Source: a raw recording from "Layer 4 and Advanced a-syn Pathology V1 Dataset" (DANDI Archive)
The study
Alpha-synuclein preformed fibrils, which seed Lewy-like aggregates, were injected into mouse primary visual cortex (V1). Neuronal calcium was then imaged in vivo: layer 4 at 3-6 months after injection, and other mice at a later stage of pathology.

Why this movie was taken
It is one of many runs collected to follow V1 activity, not chosen for what it shows, and may be uneventful. Live Scnn1a-Cre:GCaMP8s mouse 1270, 6 months after injection; the file does not say whether it received fibrils or was a control. Two-photon imaging of GCaMP8s, mainly in layer 4 excitatory neurons, brighter when they fire; it does not label aggregates. The run is labelled DG, read as drifting gratings; stimulus times are not stored. Left: fluorescence, fixed contrast. Right: same field, dF/F above each pixel's 30th percentile, black 0% to white +52%; fine speckle is noise, embossed edges are tissue motion. 150 frames, 0.4 s apart (four 10 Hz raw frames averaged), 0-59.6 s, excerpted from raw frames 243-842 of 1500. Rigidly aligned and smoothed; bleaching not corrected. Averaging blurs fast events. Spatial scale not recorded; orientation may be rotated or mirrored.

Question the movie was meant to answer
During a visual stimulation run, do cells or the wider field change in brightness, and if so where, when and how synchronously?

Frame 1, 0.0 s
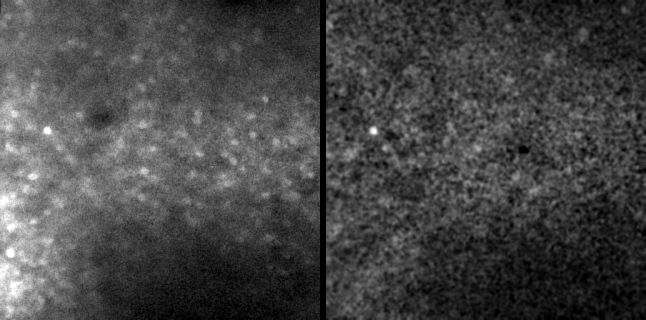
Layer 4 excitatory neurons of mouse V1 receive visual input from the thalamus and from one another, and pass it mainly to layer 2/3, while local inhibitory cells limit how many fire and for how long. When a neuron spikes, calcium enters through voltage-gated channels and binds GCaMP8s, so its soma brightens and then fades over a fraction of a second to seconds as calcium is cleared. In other recordings from mouse V1, drifting gratings drive mostly scattered neurons tuned to a particular orientation or direction, while arousal and locomotion shift the wider population. This run can show which cells fire together here, but not whether they carry alpha-synuclein aggregates.

At this moment the population looks mostly quiet, with one strongly active cell: a compact soma near the round dark gap, probably a blood vessel, stands near the top of the dF/F range. A fainter neighbour may also be active. Many other somata are visible in raw fluorescence but barely rise above their own baselines, so their brightness mainly reflects resting calcium and indicator level. A weak, diffuse elevation covers much of the surrounding neuropil, the mesh of dendrites and axons. It could be low-level shared activity, but uncorrected bleaching could also lift an opening frame.

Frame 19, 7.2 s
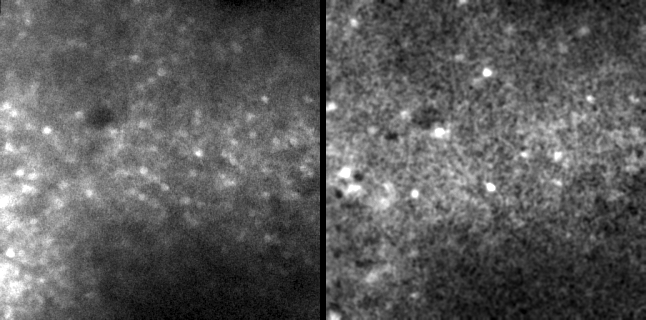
Activity passes from one layer 4 neuron to a changing set of cells, then broadens by 7.2 s. The cell active at the start stays bright through 3.6 s and weakens from 4.4 s, but still stands above its surroundings at 7.2 s, as expected when firing tapers and calcium is cleared. A second soma, near the edge of the imaged field, is active by 1.6 s, strengthens by 4.8 s and remains bright, probably through repeated spiking. From 4.8 s its signal also runs into a short process, as calcium entering a dendrite would look. Another brightens at 4.4-5.2 s and is dim again by 6.0 s. A cell beside the vessel is on by 6.0 s, and several scattered somata have joined by 7.2 s. These staggered onsets fit differently tuned neurons or spontaneous firing; without stimulus times, neither can be assigned.

The neuropil signal dips at 3.6 s and climbs to about 23% above baseline by 7.2 s, so bleaching alone cannot explain the diffuse elevation noted earlier. Arousal or shared synaptic drive could contribute to the rise. Because resting somata and the cell-poor region move with it in near proportion, altered light delivery or collection is also plausible.

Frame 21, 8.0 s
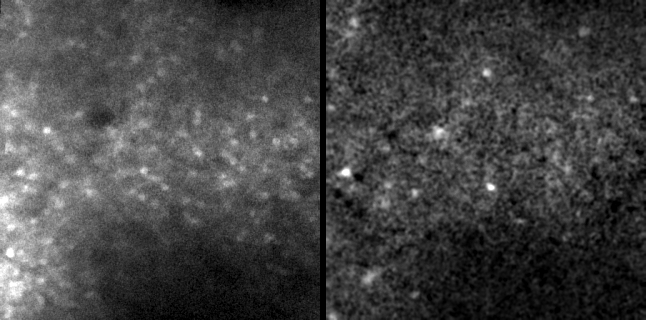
The brief, broad activation seen at 7.2 s collapses within 0.8 s, leaving only a few layer 4 neurons clearly active. Several scattered somata, including a group far from the vessel, have sunk almost into the surrounding signal by 7.6 s. The cell beside the vessel and another soma in the cell-rich band fade more gradually through 8.0 s. Firing has probably slowed or stopped in these cells, with calcium clearance and GCaMP8s unbinding setting the decay; larger calcium loads would take longer to clear. One compact soma in the cell-rich band stays bright, probably through continued spiking. Another near the edge of the imaged field also persists. The dark spot beside it is a separate resting soma, visible in raw fluorescence but below its own run-wide baseline, and it does not dim further while its neighbour stays bright. Spiking therefore explains the bright cell better than displacement between the two.

The neuropil falls alongside the somata, from about 23% to 13% above baseline, by similar amounts in the cell-rich band and in cell-poor tissue. Resting somata dim in near proportion. Loss of shared synaptic drive could do this, but so could a change in light delivery or collection. Without stimulus times, the decline cannot be called a grating offset.

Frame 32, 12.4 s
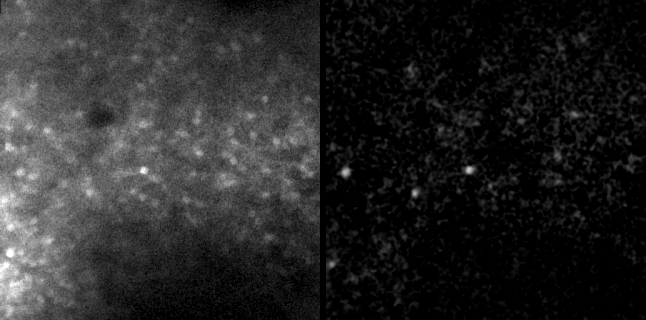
Layer 4 activity moves to a new set of neurons rather than ending with the earlier burst. By 8.8 s, a cluster of somata far from the vessel brightens as the compact soma fades. Its members differ in timing: one peaks near 10.0 s, while another, active at 8.8 s, dims and brightens again by 10.0 s, as renewed spiking would produce. Nearby cells could share thalamic or recurrent input. A soma bordering the cell-poor region stays bright from 9.2 to 11.6 s, probably through sustained spiking, and the cell near the edge of the field stands out most strongly of all at 11.6 s before weakening by 12.4 s. Another in mid-band builds from 10.8 s, peaks near 12.0 s and is still clear at 12.4 s, after the cluster has faded.

The neuropil drops between 11.6 and 12.4 s by similar amounts across cell-rich and cell-poor tissue, while this mid-band neuron still stands out. Shared drive may have fallen, but resting somata dim with the tissue and keep their pattern, so altered light delivery or collection is a strong alternative. The drop therefore cannot be read as network silencing or a grating offset.

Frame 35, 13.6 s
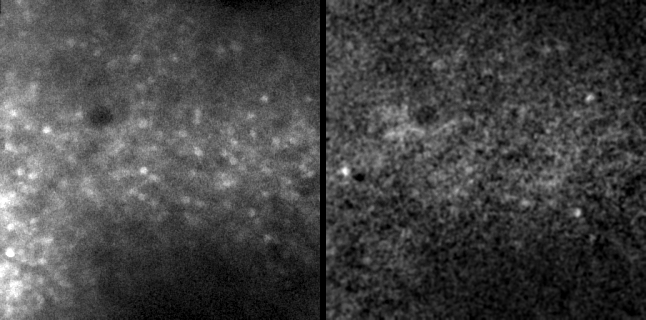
The mid-band layer 4 neuron that led at 12.4 s fades steadily and is barely above its surroundings by 13.6 s, as its firing slows and calcium is cleared. The long-active cell near the edge of the field is also winding down: its contrast against nearby tissue has fallen by more than a third since 11.6 s. Another neuron, bordering the cell-poor region, emerges by 12.8 s and keeps strengthening, probably through repeated spiking. A third, farther from the vessel, is faint at 13.2 s and clear at 13.6 s. The staggered handover continues even though the neuropil reaches its minimum at 12.8 s, so that low was not network silence.

Between 13.2 and 13.6 s, the diffuse signal jumps by about 11%, almost evenly across cell-rich and cell-poor tissue. Shared synaptic drive or arousal could excite many dendrites and axons together. However, curved bright streaks flank the vessel and the tissue shifts slightly, so movement probably contributes, and resting somata rise nearly in proportion, as a change in light collection would also give. Many somata do not stand out above this rise, which argues against synchronous strong firing.

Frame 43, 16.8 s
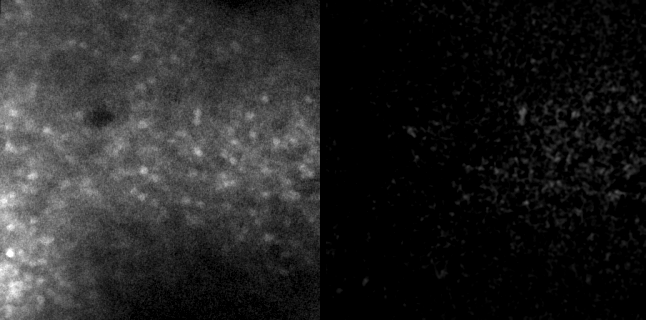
The layer 4 neurons that led at 13.6 s fall quiet one by one, and no strongly active cell replaces them. The neuron far from the vessel is still bright at 14.0 s but weak by 14.8 s, while the one bordering the cell-poor region fades more slowly and remains faintly visible at 16.4 s, probably through sparse spiking or a larger calcium load. The cell near the edge of the field has faded by 14.4 s. Its resting neighbour does not brighten until 15.6 s and is weaker again by 16.8 s, so the two are not simply exchanging places; the first has probably stopped firing, though a small shift in depth could add to both changes. Around 15.2 s, the neuropil rises most in the cell-rich band away from the vessel, as local synaptic drive could produce, though dark and bright edges still accompany it.

Between 16.4 and 16.8 s the diffuse signal falls by about 10%, even in the cell-poor region and most on the vessel's side, leaving most tissue at or below baseline. Resting somata dim nearly in proportion and keep their pattern, so uneven light delivery or collection explains the collapse better than a shift of the focal plane. Synchronous loss of activity remains possible but is not shown.

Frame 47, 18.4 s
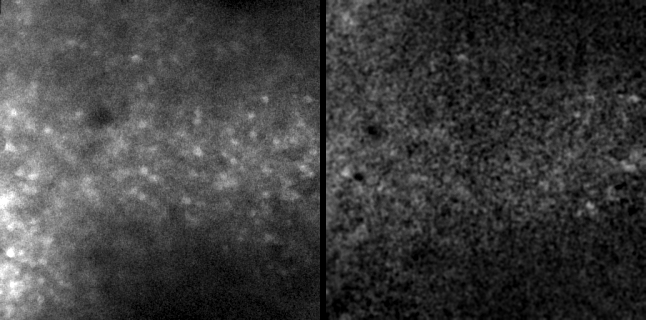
The layer 4 field recovers over about a second, returning to about 11% above baseline by 18.4 s. Signal stays low through 17.2 s, then rises from 17.6 s, first away from the vessel and later around and beyond it, including in cell-poor tissue. A travelling wave of activity could look similar, but resting somata rise with the tissue in both regions, so much of the recovery may come from light delivery or collection. Renewed synaptic drive could still contribute.

A few cells do change against their surroundings. The soma that was active at the start dims by about a third at 18.0 s as the tissue around it brightens, so it may have dropped to a lower resting calcium level or slipped slightly out of focus. The cell near the edge of the field begins to strengthen again by 18.4 s. Some neurons may also be firing: a few mid-band somata stand out at 17.6 s and soon merge into the neuropil, while a close pair bordering the cell-poor region brightens by 18.0 s and remains visible at 18.4 s. Local spiking is plausible for them, but the field shows no synchronous strong firing.

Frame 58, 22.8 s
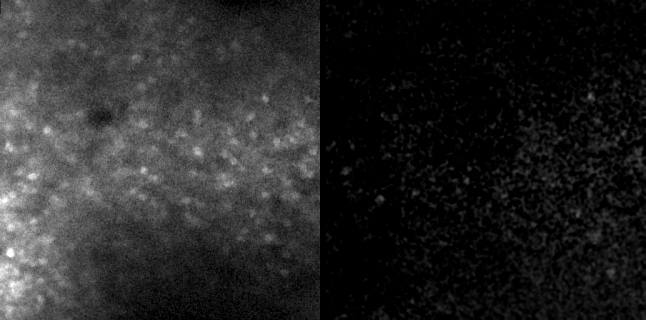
A small group of layer 4 neurons fires nearly together, the clearest coincident somatic activity since the 7.2 s burst. Two somata in the cell-rich band on the vessel's side are rising by 18.8 s and bright by 19.2 s, having been indistinct at 18.4 s. One fades mostly by 20.0 s, while the other declines more slowly through 21.2 s, probably because it keeps spiking or took up more calcium. Two compact somata far from the vessel also brighten at 19.2 s, and one remains visible at 20.8 s. Shared thalamic or recurrent input could recruit such a sparse set, but a grating response cannot be assigned.

The soma near the edge of the imaged field brightens with them and stays visible at 21.2 s despite the low field, so it is probably spiking again.

The neuropil falls by 21.2 s, rebounds at 22.0 s without strongly active somata, and is low again by 22.4-22.8 s. These swings include cell-poor tissue, and resting somata keep their pattern through them, so they may reflect light delivery or collection as well as any change in synaptic drive.

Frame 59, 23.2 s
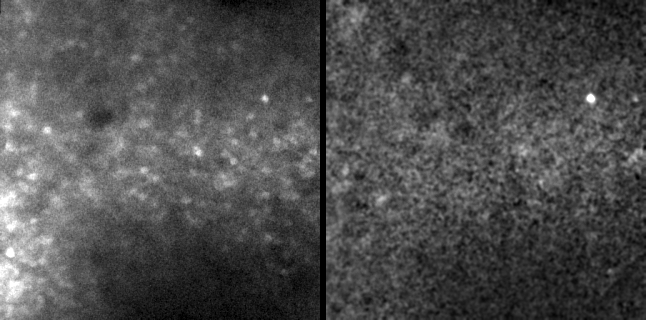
A single layer 4 neuron fires strongly while most of its neighbours do not. A compact soma far from the vessel, where the cell-rich band meets cell-poor tissue, goes from faint at 22.8 s to the top of the dF/F range at 23.2 s. GCaMP8s can report a short burst of spikes this quickly. The soma also brightens in raw fluorescence and gains far more than the tissue around it, so spiking is the likely cause. Selective synaptic input could recruit one cell this way, but spontaneous firing could too.

The neuropil rises by about 18% across the field within the same 0.4 s, by nearly the same fraction in cell-rich and cell-poor tissue. Resting somata rise almost in step and keep their pattern, losing only a little contrast, so the focal plane has probably not moved much. A change in light delivery or collection would raise everything together in this way. Shared synaptic drive across dendrites and axons could add to it, but the rise is poor evidence for network-wide excitation.

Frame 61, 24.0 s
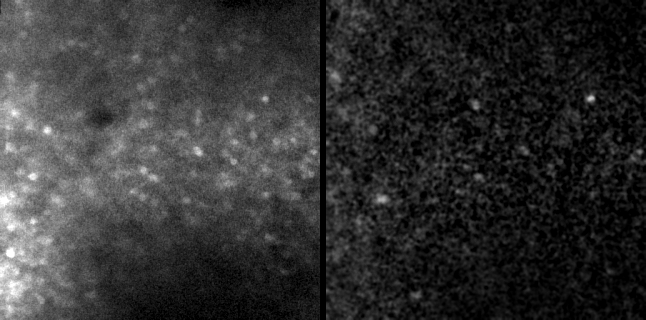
The neuron that fired strongly at 23.2 s is now recovering: its soma is still very bright at 23.6 s and clearly dimmer by 24.0 s. That decline, while the cell stays in place and visible in raw fluorescence, fits a short burst followed by calcium clearance, and supports spiking as the main cause.

A sparse set of other somata stands out by 24.0 s, mostly in mid-band, with one in cell-poor tissue. Some may have begun firing at modest rates, and they are easier to see as the surrounding signal falls. The soma on the vessel's cell-rich side, which also fired at 19.2 s, is weak at 23.2 s, nearly lost at 23.6 s and bright at 24.0 s while its surroundings dim, so renewed spiking is plausible for it.

The neuropil falls in two steps, from about 17% to 10% and then 6% above baseline, cell-poor tissue included. Resting somata fall with it and do not sharpen appreciably. The reversal therefore fits a passing change in light delivery or collection, or waning shared drive, better than a return of focus.

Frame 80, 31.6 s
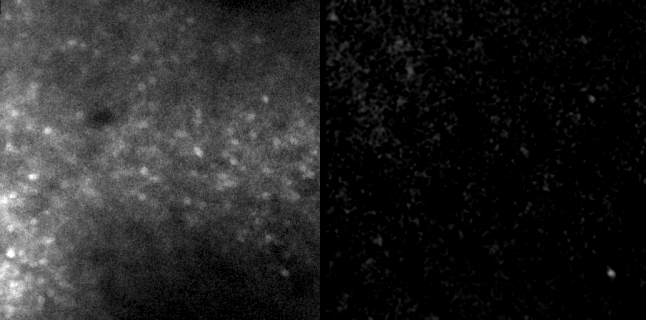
Layer 4 activity passes through small, overlapping sets of neurons. Among three neighbours beside the brightest cell-rich tissue, two brighten together at 24.8 s, one already active at 24.0 s, and fade by 26.0 s. The third is bright from 26.0 to 28.0 s, and one of the first pair returns with it at 27.2 s. Partial coincidence of this kind suggests some common input as well as each cell's own firing.

The neuron that fired strongly at 23.2 s fires again at 27.2 s, almost to the same height, and fades over about a second; it rebrightens more weakly at 30.4 s, alongside a mid-band pair. An isolated soma in cell-poor tissue, faint through 28.0 s, builds to a peak near 30.0 s and is still visible at 31.6 s. It also gains raw fluorescence, so sustained spiking is likely.

The neuropil is low at 25.6-26.8 s, jumps by about 15% across the field at 27.2 s and collapses again by 31.6 s while the isolated soma stays visible. Shared drive may fluctuate, but cell-poor tissue and resting somata follow these swings, so a change in light collection remains plausible. The low is not complete silencing, and a grating response cannot be assigned.

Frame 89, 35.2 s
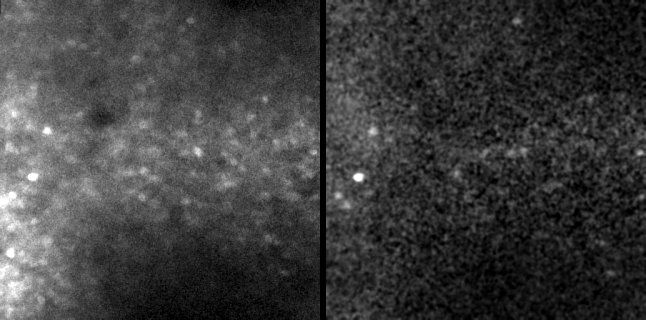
A local group of layer 4 neurons becomes active beside the brightest cell-rich tissue as the isolated neuron falls quiet. That isolated soma dims from 31.6 to 32.8 s and is barely visible by 33.6 s, as expected when spiking stops and calcium is cleared.

In the new group, one soma is active by 33.6 s and two neighbours join by 34.0 s. One of them is the neuron that was active at the start. The middle one, which earlier appeared as the dark neighbour of the edge cell, stays bright at 34.4 s while the others weaken, then reaches the top of the dF/F range by 35.2 s as both rebrighten and another soma appears close by. Its resting brightness has also risen slowly since about 20 s, perhaps because the tissue settled in depth, but its fast rise since 33.6 s is best explained by spiking. The main three also brighten in raw fluorescence. Their partly separate time courses suggest common input plus each cell's own firing, though a grating response cannot be assigned.

The neuropil is lowest at 32.4 s and much higher by 35.2 s, somewhat more around this group. Local synaptic drive may contribute, but cell-poor tissue and resting somata rise too, so altered light collection remains plausible.

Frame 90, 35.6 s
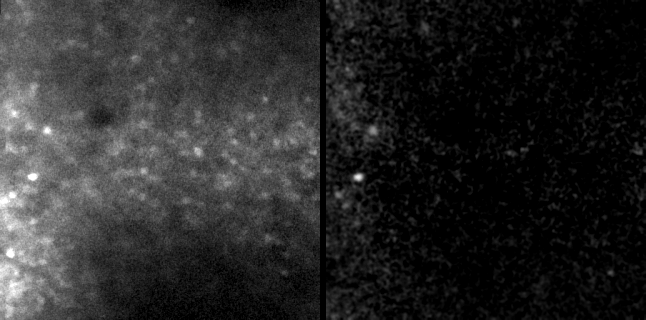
The local layer 4 group remains active while the diffuse signal around it collapses within 0.4 s. Its brightest neuron has come down from the top of the dF/F range but still stands as far above its surroundings as before, so it is probably still spiking or clearing a large calcium load. The neighbour toward the vessel and the weaker pair also dim. Because the tissue around them falls too, their dimming is not clear evidence that they stopped firing. Elsewhere, a faint mid-band soma is lost, and the few other somata that stood out at 35.2 s are faint or gone.

The neuropil loses about 9% across cell-rich and cell-poor tissue, and resting somata dim with it while keeping their pattern. A change in light delivery or collection could do this, as could falling shared drive; a focal shift is not evident. A weak elevation survives mainly around the active group. Local synaptic activity could sustain it, but uneven light across the field could leave the same pattern.

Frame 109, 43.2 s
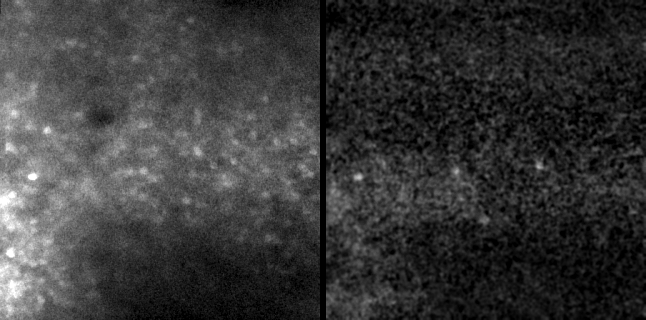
One layer 4 neuron in the local group fires strongly again and then winds down. It returns to the top of the dF/F range by 36.8 s while the neuropil is low and stays there through 40.4 s, so renewed spiking is likely. It then weakens at 41.2 s, recovers partly at 42.0 s and is weaker but still clear at 43.2 s. Such a slow, uneven decline suggests tapering firing as well as calcium clearance.

Other cells join only briefly. By 38.0 s a neighbour in the group and two mid-band somata brighten together; shared input could recruit them. The neighbour is still bright at 39.2 s, but all three are faint or lost by 40.8 s. An isolated soma in cell-poor tissue peaks at 40.0-40.4 s and fades by 42.0 s. The mid-band pair reappears weakly at 43.2 s, perhaps recruited again.

The neuropil rises at 39.2 s, most on the group's side, falls, and rises again at 43.2 s. This last rise forms broad bands across the scan, which favours a change in light or position during the scan over patterned synaptic drive. No grating response can be assigned.

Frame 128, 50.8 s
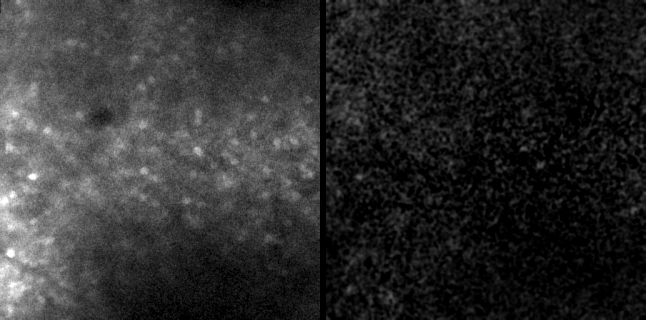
Layer 4 settles into sparse, staggered firing, with no cell approaching the strength of the local group seen earlier. A mid-band neuron is bright at 44.4 s and gone by 45.2 s, as a brief burst would produce. A compact soma farther from the vessel appears weakly at 44.4 s, is lost at 45.6 s and is active again from 46.0 to 48.4 s, strongest at 46.8 s, probably through one longer bout of spiking. Another within the brightest cell-rich tissue stands out at 48.4 s and then fades, while one at the field's far edge flickers from 46.0 s and is clear by 50.0 s. The group's leading soma remains weakly visible. Its dips near 45.2 and 49.2 s coincide with lows of the whole field and it stays prominent in raw fluorescence, so they do not show that it stopped firing.

The neuropil collapses by 45.2 s and stays mostly low through 49.6 s while these cells act, so local firing outlasts the low. By 50.8 s it rises field-wide, including cell-poor tissue, with the vessel and resting somata rising in near proportion. Altered light collection could explain this, and shared drive may contribute; it is not clear renewed excitation.

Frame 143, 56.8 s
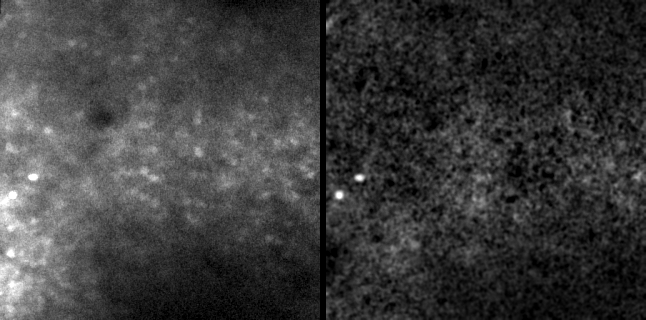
Two layer 4 neurons of the local group active earlier fire strongly in an overlapping sequence. The one farther from the vessel starts first: it is weakly active from 54.0 s and clear by 54.8 s. Both are bright at 55.2 s, when the one nearer the vessel reaches the top of the dF/F range. It stays there until 56.0 s and eases by 56.8 s. Its neighbour drops back at 55.6 s, stays modest through 56.4 s and then brightens sharply at 56.8 s. Both also gain raw fluorescence, so spiking is likely. Shared input may recruit them together at 55.2 s, but the second rise of only one cell suggests separate bursts. A few other somata, mostly in mid-band, stand out at 56.0 s and most are weaker or lost by 56.8 s.

The pair follows a mostly low field from 52.0 to 53.6 s, when almost no soma stands out, yet resting cells remain sharp in raw fluorescence. The neuropil then rises, patchily by 56.0 s. Shared synaptic drive may contribute, but the tissue shifts and resting somata lose their usual pattern from 55.6 to 56.8 s, so movement or a focal shift probably does too. No grating response can be assigned.

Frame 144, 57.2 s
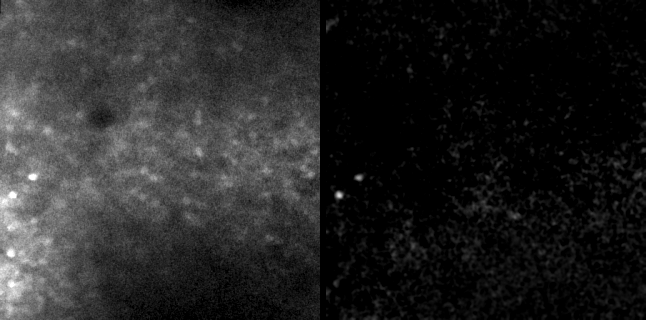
The two neighbouring layer 4 neurons begin to separate, about 0.4 s after the second rise of the one farther from the vessel. The cell nearer the vessel, which has been bright since 55.2 s, has dropped further, while its neighbour stands as far above nearby tissue as before. That fits tapering firing and calcium clearance in the first cell, and a more recent burst in the second. Both stay in place and remain bright in raw fluorescence, which supports spiking. The neighbour's dimming is shared with the surrounding tissue, so it does not show that this cell has stopped firing. No other soma clearly takes over.

The neuropil falls by about 11% across the field within the same 0.4 s, most completely around the vessel and the cell-poor tissue beyond it. A weak signal survives in parts of the cell-rich band and in the cell-poor tissue on its other side. Because the loss does not follow cell density, and the resting somata are still altered from their usual pattern, uneven focal movement or light collection probably contributes. Falling shared drive may add to it, but this is neither clear network silencing nor an assignable grating offset.

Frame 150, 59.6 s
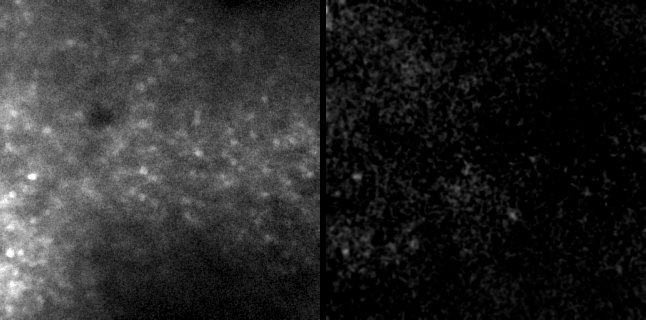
The two neighbouring layer 4 neurons complete their wind-down as a few other cells fire weakly. The one nearer the vessel is faint by 57.6 s, while its later-firing neighbour fades over about two seconds and is barely visible at 59.6 s. This slower decline probably reflects calcium clearance, perhaps with a few late spikes. The first cell regains some signal by 59.6 s, but its surroundings rise too, so renewed firing is uncertain.

A soma at the band's cell-poor border strengthens through 58.8 s and then weakens. Another, within the brightest cell-rich tissue, appears at 58.8 s and is weaker by 59.2 s. Their brief, separate time courses fit sparse spiking.

The neuropil stays mostly low through 58.8 s, then rises on the vessel's side, including cell-poor tissue, as the field's edge shifts. Movement probably contributes. The excerpt therefore ends as it mostly ran: sparse, staggered somatic activity, with field-wide swings that cannot be assigned to gratings.

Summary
Layer 4 excitatory neurons combine thalamic and recurrent input under local inhibition, and GCaMP8s reports the calcium that enters when they spike. Over this minute, the population fired sparsely and in turns, and most busily in the first 11 s. One neuron was active at 0 s, weakened from 4.4 s and had almost faded by 8 s, while another near the edge of the field stayed bright from 1.6 to about 13 s. About 20 somata stood out at 7.2 s; after about 11 s no more than about eight did at once. Several cells brightened together at 19.2 s, and a single neuron fired strongly at 23.2 s and again at 27.2 s. An isolated cell peaked near 30 s. The strongest local activity came from a group beside the brightest cell-rich tissue at 33.6-40.4 s, and it included the opening neuron. Two members of that group fired again, overlapping, at 54-58 s. The neuropil repeatedly rose and collapsed, cell-poor tissue included, over a slow decline that bleaching or drift could cause.

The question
The movie answers this partly. Individual neurons clearly change brightness, mostly in the cell-rich band. Their onsets are usually staggered, with limited coincidence at 7.2, 19.2, 24.8, 35.2 and 55.2 s; I saw no synchronous strong firing across the population. The wider field also changes by about 9-18% within 0.4 s (13.2-13.6, 16.4-16.8, 22.8-23.2, 26.8-27.2, 35.2-35.6 and 56.8-57.2 s). These swings are nearly synchronous across tissue, and resting somata rise and fall with them almost in proportion. Most leave the pattern of resting somata unchanged, so they look more like changes in light delivery or collection than shifts of focus; tissue movement is clearest at 13-16 s and 55-58 s. Shared neuropil activity, which is coherent over at least 200 µm in layer 2/3 of mouse V1 [PMC5519560], could add to them. A spontaneous run from another mouse shows similar swings, so gratings are not needed to produce them. Without stimulus times, no response can be assigned to gratings. The run also cannot show any effect of alpha-synuclein, since treatment and aggregates are unknown.

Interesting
1. The same neighbouring neurons beside the brightest cell-rich tissue are active together at 33.6-40.4 s and again at 54-58 s. They may share input or tuning. Spiking is likely, shared input only possible. Motion-corrected traces from the full run, compared with distance-matched pairs and aligned to gratings, would test this.

2. Some cells stay bright for seconds, notably the group's leading neuron at 36.8-40.4 s and the isolated soma around 30 s, while the neuron at 23.2 s dims within about a second, twice. This could reflect sustained versus burst firing, or different calcium clearance. I am moderately confident that the durations differ, but not why. Spike inference on unaveraged data, ideally with cell-attached recording, would help.

3. Near the edge of the field, one soma is bright until about 13 s beside a dark spot. That spot is a second soma, which later leads the local group. They are two cells with separate histories, not one cell moving. The second cell's resting brightness climbs slowly from about 20 to 32 s, so slow drift in depth may add to its early darkness; that part is a guess. A static red marker and fast volumetric imaging would separate drift from activity.

